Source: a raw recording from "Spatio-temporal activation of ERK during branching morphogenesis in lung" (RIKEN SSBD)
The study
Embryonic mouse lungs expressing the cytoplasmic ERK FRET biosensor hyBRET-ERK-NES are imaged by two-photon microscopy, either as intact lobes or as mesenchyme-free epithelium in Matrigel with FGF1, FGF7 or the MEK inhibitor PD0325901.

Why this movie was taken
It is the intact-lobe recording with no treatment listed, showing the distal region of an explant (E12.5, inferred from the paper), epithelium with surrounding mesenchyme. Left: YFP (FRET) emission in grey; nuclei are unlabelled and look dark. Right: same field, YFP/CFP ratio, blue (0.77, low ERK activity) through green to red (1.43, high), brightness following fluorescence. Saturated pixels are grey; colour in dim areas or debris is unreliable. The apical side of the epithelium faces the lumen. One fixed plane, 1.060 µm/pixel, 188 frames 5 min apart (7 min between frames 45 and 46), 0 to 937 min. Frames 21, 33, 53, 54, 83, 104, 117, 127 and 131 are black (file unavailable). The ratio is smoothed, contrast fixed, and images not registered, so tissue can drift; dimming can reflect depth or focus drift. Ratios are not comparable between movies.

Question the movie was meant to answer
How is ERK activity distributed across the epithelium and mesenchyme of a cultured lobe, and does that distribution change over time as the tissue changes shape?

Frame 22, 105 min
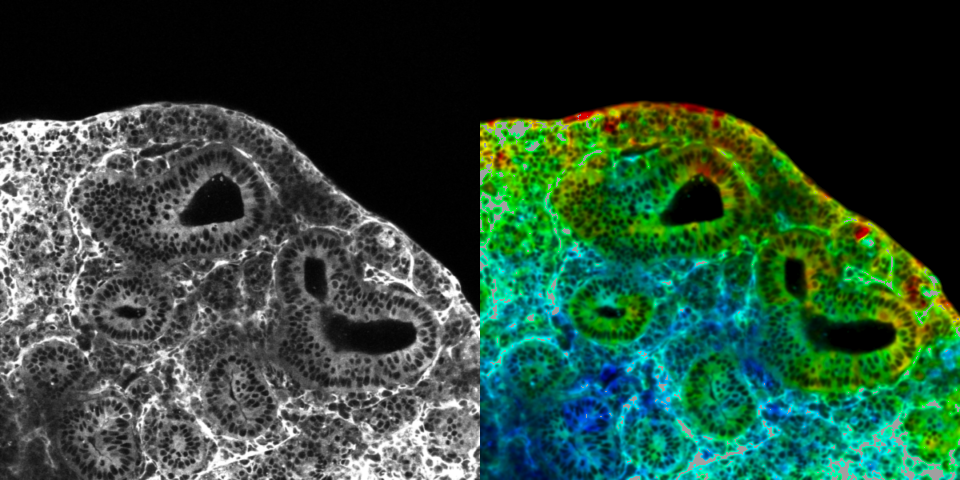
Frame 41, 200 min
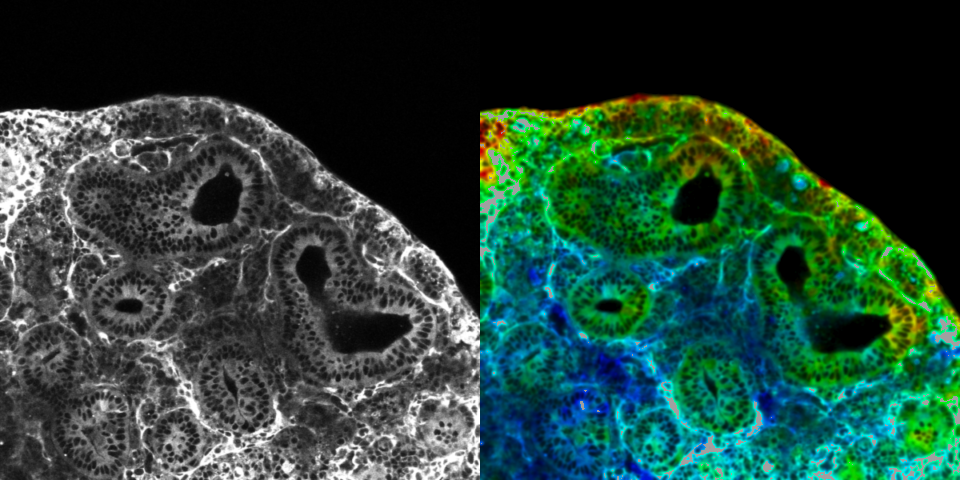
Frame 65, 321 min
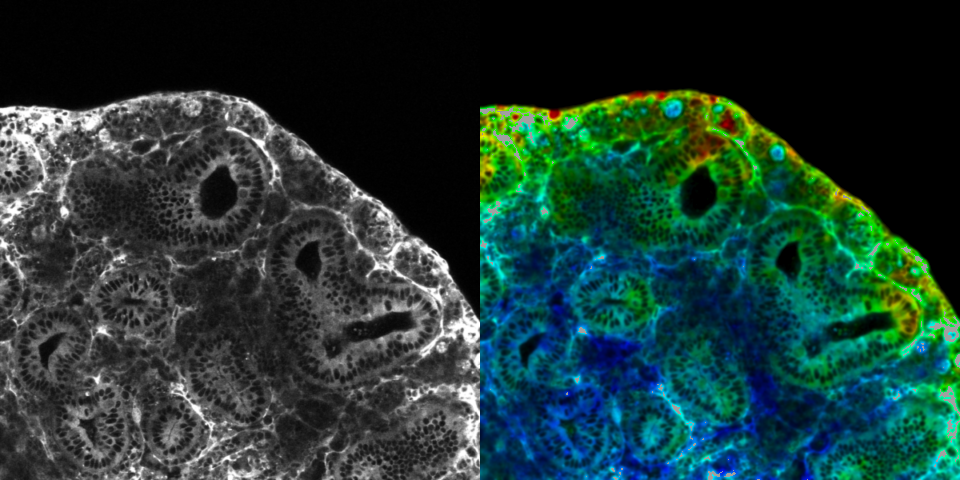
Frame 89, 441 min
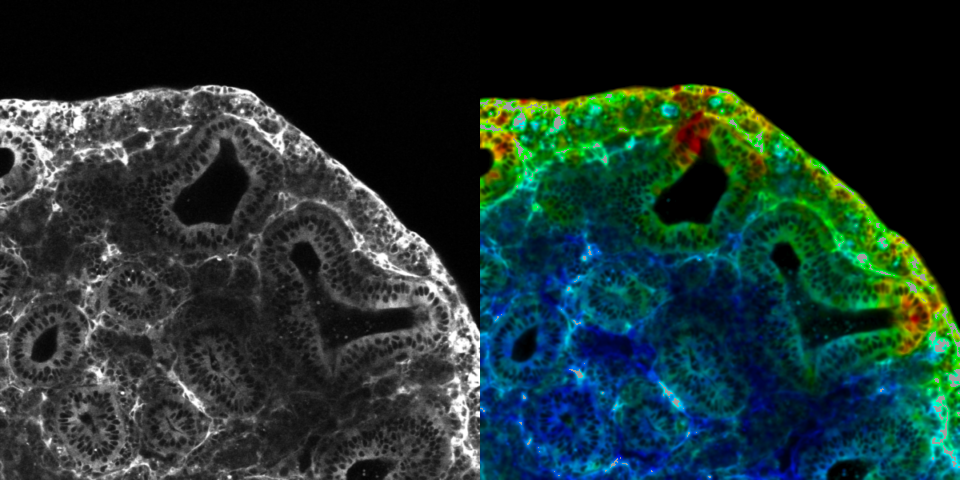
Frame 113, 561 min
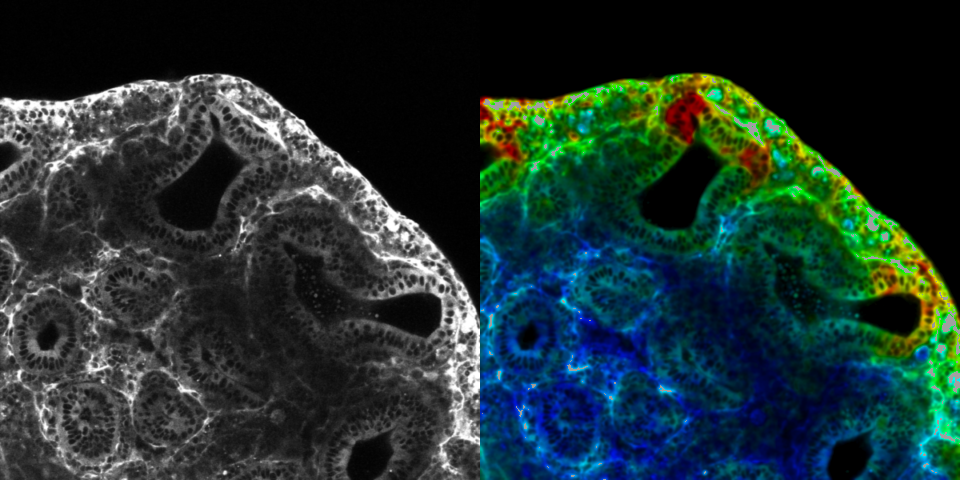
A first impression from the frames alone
Very active surface cells repeatedly sit next to rounded low-ratio cells, possibly a local ERK response to dying neighbours. Frames: at 105 min a single cell at the top of the ratio scale touches a rounded low-ratio cell. At 130, 185, 200 and 241 min a flat, highly active mesothelial cell lies over or beside a cluster of such cells. Similar pairs appear at 291 and 882 min. The notes describe the two cell types but not their pairing. Known: in several other epithelia, apoptotic cells trigger ERK activation in their neighbours. Inference: if the low-ratio cells are dying, embryonic mesothelium and mesenchyme may respond in the same way. The main caveat is that the surface layer is active in general, so some pairs will arise by chance.

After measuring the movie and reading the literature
Active surface cells beside dim-signal cells by chance
In one cultured embryonic mouse lung, brief high-signal cells sometimes touch rounded low-signal cells near the surface, but no more often than expected from chance within the same stretch of tissue, so there is no good evidence that they are responding to dying neighbours.

Do very active cells at the surface of an embryonic lung respond to dying neighbours? Two needed tests cannot be run: there is no death marker, and no intact lobe with an inhibitor. What can be tested is whether the pairing beats chance. In this one explant it does not clearly do so.

The pairs are visible. At 105 min a cell at the top of the ratio scale touches a bright low-ratio body, stays red about 15-20 min, and the low body was there before and after. At 130, 185 and 200 min the active partner is a thin stretch of mesothelium lit for one to three frames. Near 870-880 min a red crescent borders another low body. The 241 and 291 min examples are weaker.

The decisive count: 41 of 174 active events in frames 16-110 lay 5-10 px from a low body, against 42.7 +/- 4.8 when events are moved along the same stretch of surface. Mesothelial events give 16 of 78 against 14.5.

Several measurements went the other way. An earlier version gave 43 of 122 against 30.2 (p=0.013) and excesses for longer events. There a low body lowered its own background and so made neighbours look higher. With that corrected, moving events over the whole surface still gives an excess at some settings (p=0.027, 0.013, 0.003). Local moves reduce these to p=0.50, 0.15 and 0.09, which suggests that both cell types are commoner in the same regions. A weak rise 15-30 min after low bodies appear is one of twelve comparisons. The corrected test was designed after seeing the first, and the ring test misses partners at 30% of bodies or fewer. A minority response remains possible.

Processing could contribute. The ratio is smoothed, which makes a halo round low bodies; colour is capped; the rim is high; and one plane lets cells enter and leave, which may explain one-frame flashes.

High ratio is not always ERK. After a MEK inhibitor the median ratio of isolated epithelium falls from 1.34 to 1.17, yet 36 high objects remain in frames 16-22, about half rounded and evenly filled, about ten thin spindle cells. A zebrafish study reports MEK-independent signal at M-phase entry (PMC6337290). In this lobe few multi-frame events look mitotic, and the frame 22 cell's uniformity is unremarkable, so mitosis is a caveat, not the explanation.

The nearest known result is apoptosis-triggered ERK waves in epithelial monolayers (PMC11308913). This movie does not extend it. The other movie has no mesothelium, and the source paper could not be read.

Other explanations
1. Local ERK response to dying neighbours, about 12% for a minority of bodies. For: low body precedes the red neighbour at frame 22 and at 174-177; the 15-30 min bump; the residual excess at the strictest low threshold. Against: 41/174 against 42.7 by local chance; death unproven.
2. Shared partner process (engulfment, fragment, breaking-up dividing cell) for individual pairs, about 5%. For: tight apposition at frame 22. Against: low body present earlier.
3. Optical, display or edge effect as the main cause, about 13%. For: ratio is smoothed, colour is capped at 1.43, outer rim is high, tissue moves through one plane, many flashes last one frame. Against: frame 22 and 34 cells are discrete, several frames long and inside the tissue.
Identity of low bodies: dying clusters, debris-laden phagocytes or viable low-ratio cells. Bright, vacuolated and persistent favours the first two; untested.

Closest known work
Nearest to the claim: PMC11308913 (passages opened), apoptotic MCF10A cells trigger ERK waves in neighbours, citing Gagliardi 2021. Same: the proposed mechanism. Differs: starved epithelial monolayer; here mesothelium and mesenchyme, and no excess of active neighbours. Nothing is left as new, since the extension is not supported.
Nearest to the caveat: PMC6337290 (passages opened), zebrafish ERK FRET sensor; patchy signals at M-phase entry remain after a MEK inhibitor, which the authors attribute to possible CDK1 phosphorylation. Same: inhibitor-resistant high signal. Differs: blastula; here mitosis is judged from YFP shape.
PMC10108703 (search opening only): EGFR signalling and dying cells in Drosophila epithelia; different system.
PMC4337632 (passages opened): propagating ERK spreads in mouse skin linked to G2/M progression.
PMC11364422 (passages opened): ERK FRET in embryonic lung epithelium; the passages returned do not concern mesothelium or dying cells.

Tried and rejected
First ring test: deficit near low bodies, halo handled differently in data and null; replaced by a check. First edge test: an excess (up to p=0.013), set aside because low bodies lowered their own local background and the null allowed grey pixels and halo positions; replaced by a check, which was designed after seeing a check, so it is not a pre-planned test. YFP uniformity as a mitosis marker: separated the frame 34-35 cell but not frames 22 or 58-59. Two last literature searches returned no title or opening on this pairing.

